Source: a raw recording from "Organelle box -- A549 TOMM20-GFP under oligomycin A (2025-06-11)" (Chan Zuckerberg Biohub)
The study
Live, uninfected A549 human lung adenocarcinoma cells, endogenously GFP-tagged at TOMM20 (mitochondrial outer membrane), were given oligomycin A (0.5 or 5 µM), which blocks mitochondrial ATP synthase, or DMSO vehicle, 3 or 21 h before the first frame. Nine fields were filmed per condition.

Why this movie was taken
It is one field of the 5 µM, 21 h condition, part of a collection comparing doses and treatment times with vehicle; it was not chosen for what it shows. Top left: TOMM20-GFP. Top right: brightfield, one plane. Bottom left: nuclear stain. Bottom right: merge, GFP green and nuclei magenta. Only 3 frames, at 21, 22 and 23 h after treatment, so cells can move, divide or detach unseen between them. Spinning-disk confocal, 0.349 µm per pixel. GFP is a maximum projection that may not span the whole cell depth. Fluorescence is reduced in size, with gamma 0.7 and fixed contrast; the brightest parts can saturate. Bleaching, drift and focus are uncorrected. Fields of one well may overlap and are not independent replicates.

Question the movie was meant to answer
What do the mitochondrial marker, the nuclei and the cells look like after 21 h in 5 µM oligomycin A, and does anything change over the next two hours?

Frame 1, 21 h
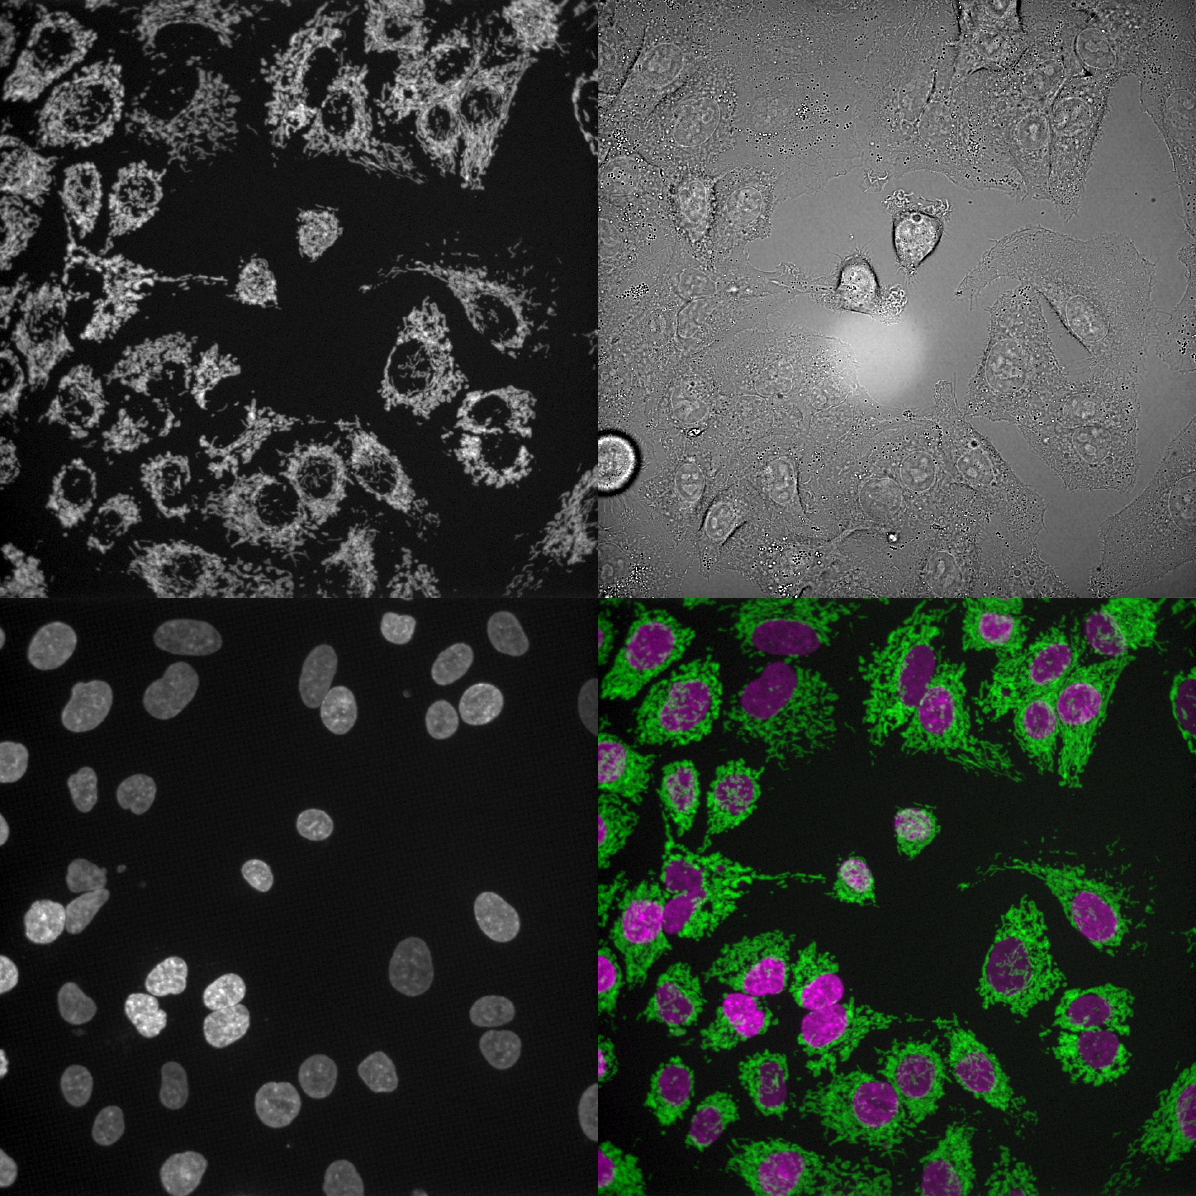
These A549 cells carry GFP on TOMM20, an import receptor that marks the mitochondrial outer membrane, so the signal reports mitochondrial shape and distribution, not membrane potential or ATP. Normally, respiration pumps protons out of the matrix and ATP synthase uses their return to make ATP. Oligomycin blocks that return path; in other work this slows respiration, raises membrane potential where the synthase was making ATP but lowers it where the enzyme was running in reverse (PMC3541538), and shifts ATP production to glycolysis, which many cancer cells can sustain in glucose. The experiment asks what prolonged block does to mitochondria and survival.

After 21 h, most cells remain attached and spread, with smooth oval nuclei, so the population has not collapsed. Their mitochondria form dense perinuclear populations of short rods and tubules, with some longer threads reaching into protrusions, rather than uniformly tiny fragments. Vehicle fields of the same collection show similar tubular mitochondria at their first frame, so 5 µM oligomycin has not left an obvious mark on shape here. Mitochondria seen across nuclei probably lie above or below them in the projection. Two cells in the open gap are small and contracted, with compact nuclei and ruffled or blebbed edges, and a third, cut by the field edge, is already round; they may be stressed, dying or poorly spread. Neighbouring pairs of bright, speckled nuclei could be recent daughters or binucleate cells, but I see no clear mitotic figure.

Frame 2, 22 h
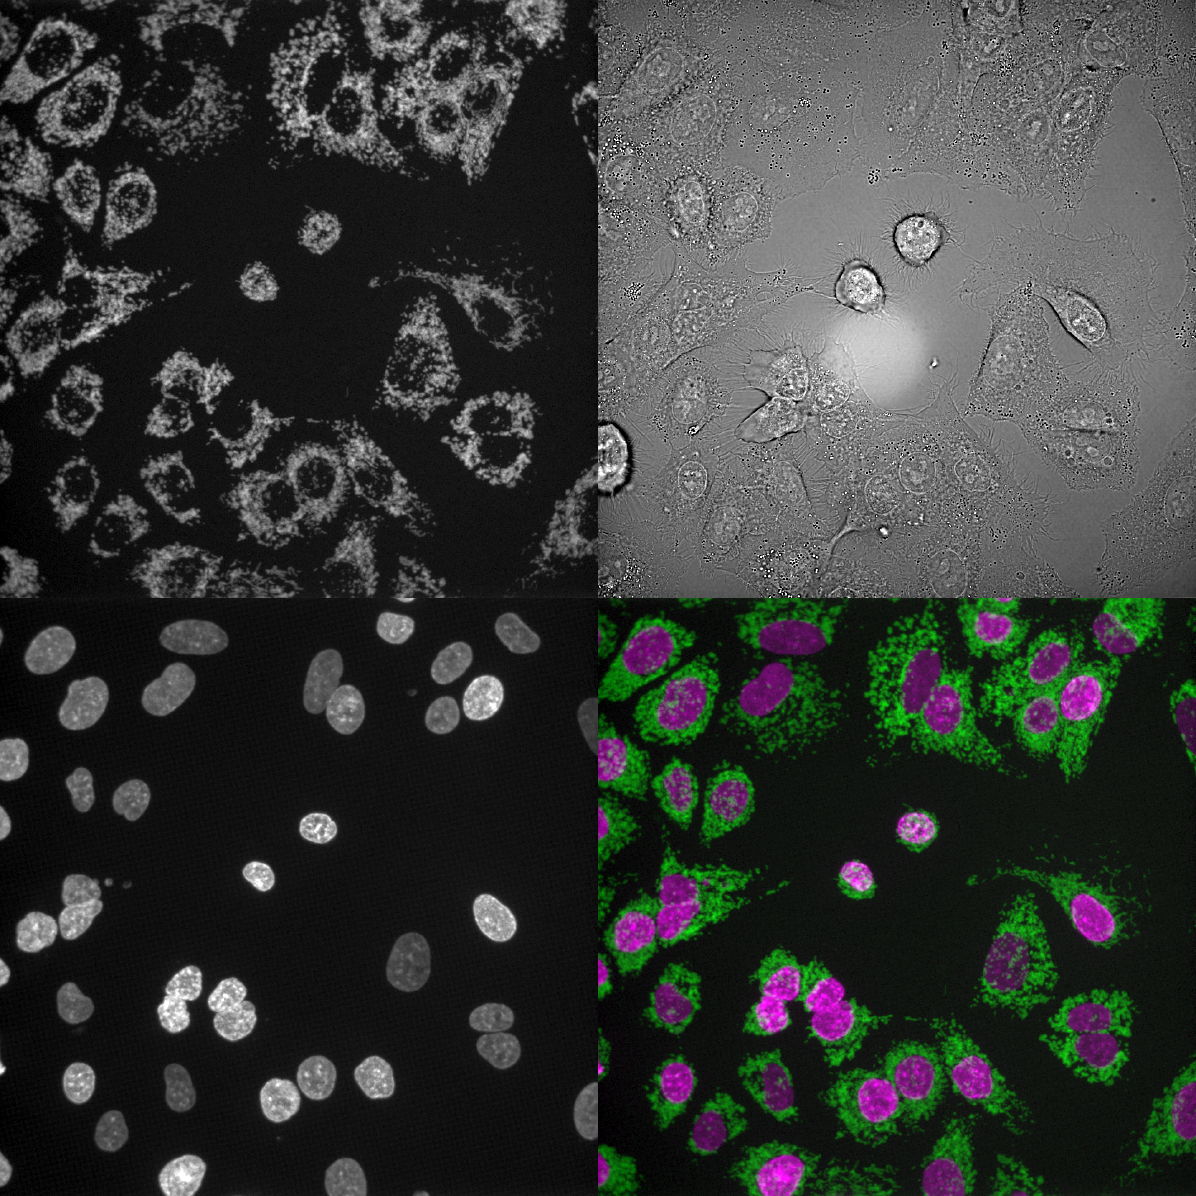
Mitochondria in many cells have broken into shorter pieces within the hour. Rods and threads, clear at 21 h in the upper cells and the large cell bordering the gap, are now mostly dots and stubs, although one cell of the upper cluster and some at the field edge keep long threads. Focus is slightly softer, but blur alone would tend to merge neighbouring mitochondria rather than separate them. Fission outpacing fusion is the likely cause; in other work, loss of membrane potential makes OMA1 cleave OPA1, which limits inner-membrane fusion, while DRP1 cuts the tubules (PMC5346411). None of these is measured here.

Some cells are also contracting. The two small cells have rounded and lost their ruffled edges, and fine radial fibres suggest retraction from adhesions. Their nuclei remain intact, so this is not obvious mitosis. Cells around the bright nuclear pairs have pulled in with similar fibres, and mitochondria have withdrawn from the far end of the long protrusion while a thin strand still spans the gap. Nuclear stain rises unevenly, by a quarter in the median nucleus but to more than 1.5-fold in about a third. Median nuclear area is unchanged, so dye build-up is a better explanation than general nuclear shrinkage.

A vehicle field at 3 to 4 h also shows mitochondrial shortening and uneven brightening between its first two frames, whereas one at 21 to 22 h changes little. Added imaging, dye or handling stress could therefore act without oligomycin.

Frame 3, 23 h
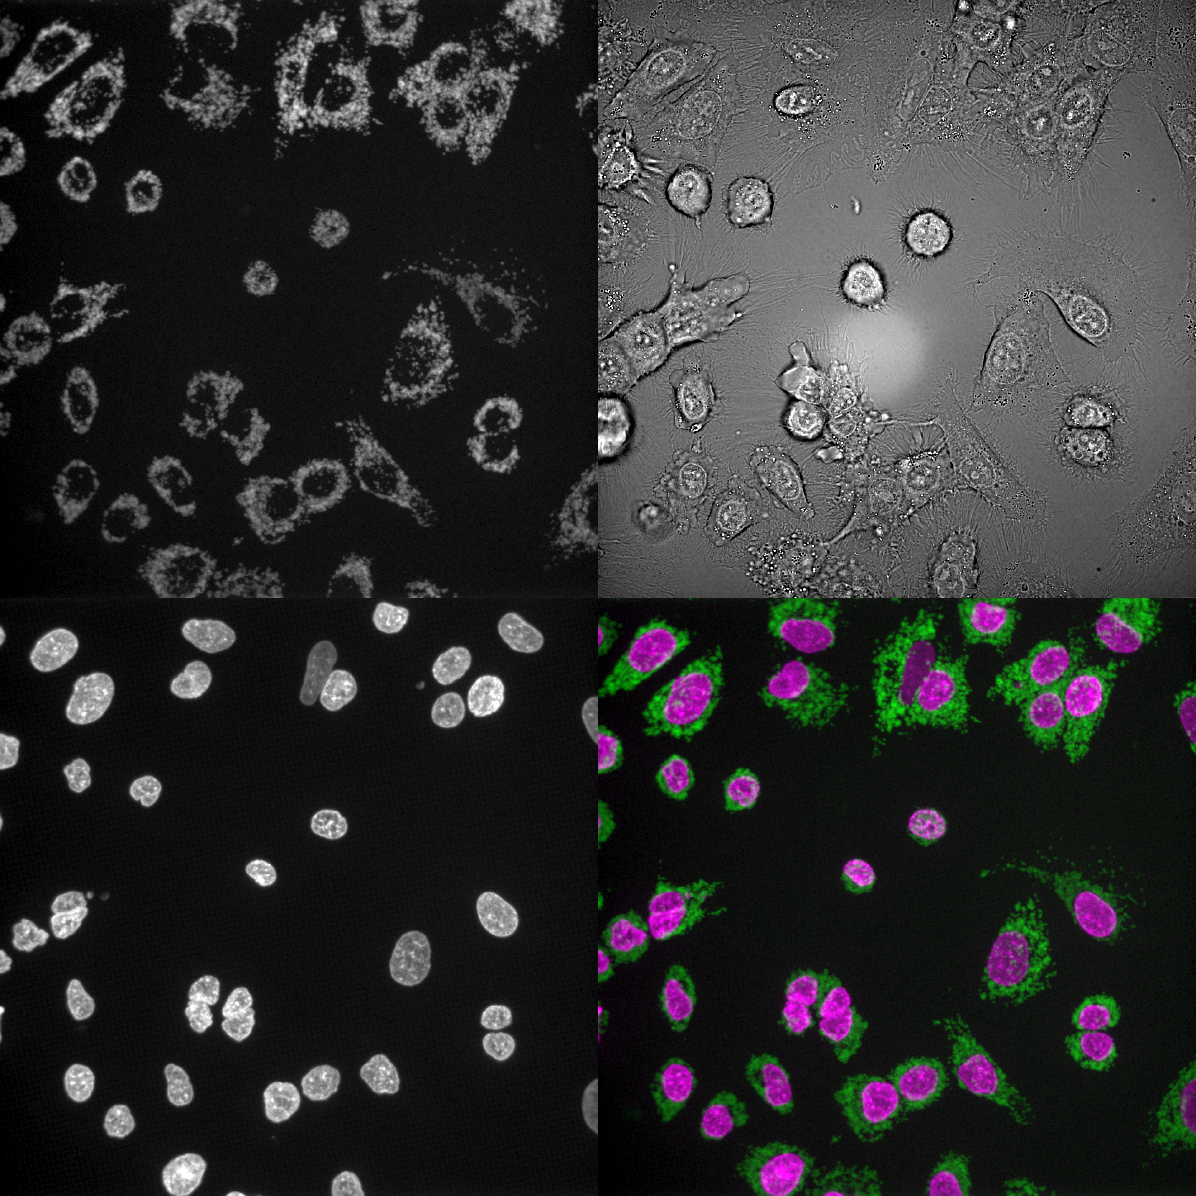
Cell retraction is spreading through the population. Two spread neighbours left of the gap have rounded up, and the paired cells at its right edge have drawn into two touching bodies, each with its own mitochondrial collar, which favours two cells over one binucleate cell. The broad, thin cells above the gap have pulled in too, and cells around the bright nuclear pairs bear smooth, organelle-poor lobes and vesicles. Radial fibres around several shrinking cells suggest that the cortex is pulling inward while some adhesions hold; in HeLa cells, rounding after partial loss of adhesion leaves such fibres and needs actomyosin (PMC10165398). Myosin contraction needs ATP, so if it drives this, energy is not exhausted.

Mitochondria remain short and crowd around the nuclei as the cytoplasm contracts. About half the nuclei have now lost more than 15% of their 21 h area, and some are creased, but I see no clear chromatin fragmentation, and the first two rounded cells keep their nuclei and TOMM20. This is severe stress, possibly early death, without proof of apoptosis.

Nuclear stain is now a little over twice its 21 h level in the median nucleus. It roughly doubles within the hour in the large, still-spread cell, whose nucleus loses only about an eighth of its area, so continued dye uptake or reduced efflux probably contributes alongside compaction. The nuclei of the two rounded gap cells, bright since 22 h, have levelled off. Dye or light toxicity is a strong rival to oligomycin: a vehicle field followed from 3 to 5 h rounds up and brightens at least as much, although one followed from 21 to 23 h mostly stays spread.

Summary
Oligomycin blocks ATP synthase, so these A549 cells would be expected to rely more on glycolysis for ATP; neither ATP nor glycolysis is measured. TOMM20-GFP reports only where the mitochondrial outer membrane lies and what shape it takes. At 21 h most cells were spread, with smooth nuclei and dense perinuclear mitochondria in rods, tubules and some long threads; two small cells in the gap were already contracted and one at the field edge was round. By 22 h mitochondria in many cells were dots and stubs, consistent with fission exceeding fusion, while some cells kept threads. The two small cells had rounded, and other cells were retracting and leaving fine radial fibres. By 23 h many more cells had rounded or narrowed, and mitochondria crowded around smaller, often creased nuclei. Median nuclear area held at 22 h, then fell by about a sixth; nuclear stain rose by about a quarter, then to a little over twice its starting level. Rounded cells kept nuclei and TOMM20, and some large cells stayed spread.

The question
Largely answered as description, not as cause. After 21 h in 5 µM oligomycin most cells in this field remain attached, with abundant, partly tubular mitochondria and mostly smooth nuclei, much as in vehicle fields at their first frame. The next two hours bring change: mitochondria shorten and retraction begins by 22 h, retraction spreads by 23 h, and nuclear stain rises unevenly, then broadly. Oligomycin is not needed for this sequence. A vehicle field filmed from 3 to 5 h shows mitochondrial shortening, rounding, nuclear shrinkage and about threefold brighter nuclei; a second 5 µM field and a 0.5 µM field at 21 to 23 h change similarly to this one. A vehicle field at 21 to 23 h mostly stayed spread with stable nuclear area and only modest brightening, so drug sensitisation remains possible, but one field cannot establish it. Light, dye or handling stress, alone or on sensitised cells, is the leading explanation. Membrane potential, ATP and death were not measured; three hourly frames leave outcomes open.

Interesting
1. Mitochondria shortened by 22 h in cells that contracted only by 23 h, clearest in the broad pair above the gap, while the large cell bordering the gap fragmented yet stayed mostly spread. Fragmentation may precede contraction without committing a cell to it. I am fairly sure of the order in these cells, not of causation, and the 3 h vehicle field suggests the same order without drug. Test: five-minute imaging with vehicle and reduced-light controls, then DRP1 or OMA1 loss.

2. Nuclear stain rose at different times in different cells, including some that stayed spread; one elongated nucleus in the upper cluster gained only about a quarter while its neighbour nearly doubled. Uneven dye efflux is a guess: A549 side-population cells, sorted by low Hoechst 33342 retention, are enriched in ABCG2 transcript (PMC2234429), but the dye here is unnamed. Because vehicle nuclei can brighten as much, oligomycin-driven ATP loss is not required. Uptake and compaction compete. Test: ABCG2 inhibitor, an ATP sensor and a histone-tagged line, with and without light.

3. Two tiny stained bodies stay beside one nuclear pair next to the gap in all three frames and brighten as those nuclei do, as DNA would. They may be micronuclei from faulty division, present before filming; debris is possible. Confidence is moderate. Test: lamin and centromere staining, counted against vehicle.

